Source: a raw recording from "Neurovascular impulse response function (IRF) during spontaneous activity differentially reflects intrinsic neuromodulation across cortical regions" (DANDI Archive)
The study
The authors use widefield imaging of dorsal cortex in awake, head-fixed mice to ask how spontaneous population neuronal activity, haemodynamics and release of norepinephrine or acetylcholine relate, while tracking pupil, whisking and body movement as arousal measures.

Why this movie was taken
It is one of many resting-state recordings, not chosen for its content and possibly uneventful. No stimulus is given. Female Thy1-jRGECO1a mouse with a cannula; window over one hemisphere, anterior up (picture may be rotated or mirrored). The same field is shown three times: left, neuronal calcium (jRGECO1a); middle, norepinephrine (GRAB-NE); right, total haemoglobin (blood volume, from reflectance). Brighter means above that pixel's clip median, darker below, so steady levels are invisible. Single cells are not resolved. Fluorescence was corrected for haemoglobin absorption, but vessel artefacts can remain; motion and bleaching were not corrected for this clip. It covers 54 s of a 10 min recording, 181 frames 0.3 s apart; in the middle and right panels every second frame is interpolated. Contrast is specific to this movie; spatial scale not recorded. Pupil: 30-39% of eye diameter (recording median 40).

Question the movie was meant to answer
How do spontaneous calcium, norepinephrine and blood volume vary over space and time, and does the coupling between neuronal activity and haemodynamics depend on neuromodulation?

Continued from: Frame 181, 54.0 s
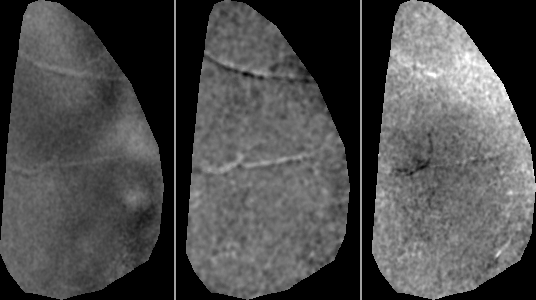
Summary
Pyramidal neurons, local vessels and ascending neuromodulatory axons share this cortex: firing recruits arteriolar dilation, while norepinephrine can alter both excitability and vessel tone. Over 54 s, pyramidal populations fired in bursts that mostly fell below half their peak within 0.3-0.6 s, repeatedly at nearly the same posterolateral site (0.0, 22.2, faintly 54.0 s), along the lateral edge and anterolaterally. Some events recruited most of the hemisphere (2.7-3.0, 11.4, 27.0, 41.7, 45.3 s). Blood volume swung more broadly, refilling and draining every few seconds, with deep lows at 3.6, 16.8, 19.8, 45.6 and 11.4 s and its highest level at 37.2 s. Superimposed regional rises followed firing by about a second, most clearly in medial cortex at 27.0-27.6 s and anterolaterally at 34.8 s. The clip ended with blood-rich frontal and anterolateral cortex around a blood-poor centre. GRAB-NE changed mostly as a whole: it fell by nearly 2% over the clip while the pupil shrank from 39 to 31% of eye diameter, with rapid fluctuations on top and a brief peak at 3.6 s. The brain shifted often (14.4, 21.6, 35.4 s), but these shifts barely tracked blood volume.

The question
This movie answers it partly. Calcium is focal and fast, blood volume broader, and norepinephrine the most spatially uniform. Local coupling is present but masked by hemisphere-wide swings. Once each moment's hemisphere average is removed, blood follows calcium at the same place with a peak near 1.2 s (mean correlation 0.39, against at most 0.08 when the calcium is shifted in time), and another clip from this mouse shows the same lag (0.51). The hemisphere averages behave differently: blood tends to be low during or just after broad calcium rises (correlation -0.47 at 0.3 s), which fits an added global influence, or partly residual haemoglobin correction. Individual bursts still vary: the lateral focus at 48.3 s and the central focus at 42.6 s gained no clear local response. Whether coupling depends on neuromodulation is not answered. Local coupling was present at both higher and lower GRAB-NE levels, with no clear relation between them. GRAB-NE opposed blood weakly and inconsistently (clearly at 36.0-39.6 s, not at 39.3-45.0 s). A sensor that cannot bind norepinephrine, imaged in another mouse, drifted by about 1% and made steps of up to 1.6% in 0.6 s, so bleaching, residual absorption and movement remain alternatives. Acetylcholine is not shown.

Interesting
1. The lateral edge fires in quick succession (49.5, 50.7, 51.3, 52.2 s) and often lies far below its usual level between bursts. Such troughs look like recruited inhibition, adaptation or lost input, but across the clip they are no deeper just after bursts than at random moments, so a fixed burst-then-silence rule is not shown. Confidence that individual troughs are real is high, their cause is unknown. Faster imaging, or silencing parvalbumin and somatostatin interneurons, would test it.

2. Blood sometimes starts to drain or refill before broad firing (2.4-3.0, 9.6-11.4, 39.6-41.4 s). Vasomotion, arousal-linked vessel tone or movement could set this global rhythm; movement was strongest at 12-14 and 26-28 s, and in awake mice fidgets drive much of the spontaneous blood signal [PMC8802326]. Confidence is moderate. Regressing blood on calcium, breathing and movement, or blocking adrenergic receptors on vessels, would separate these sources.

3. Anterolateral branches fill before medial tissue and the central vessel (36.0-37.2 s), suggesting dilation that spreads, perhaps by endothelial conduction, or simply sequential neuronal drive. Confidence is low, because artery and vein are unconfirmed and the brain moves. Two-photon diameter measurements, with endothelial conduction blocked, would decide.

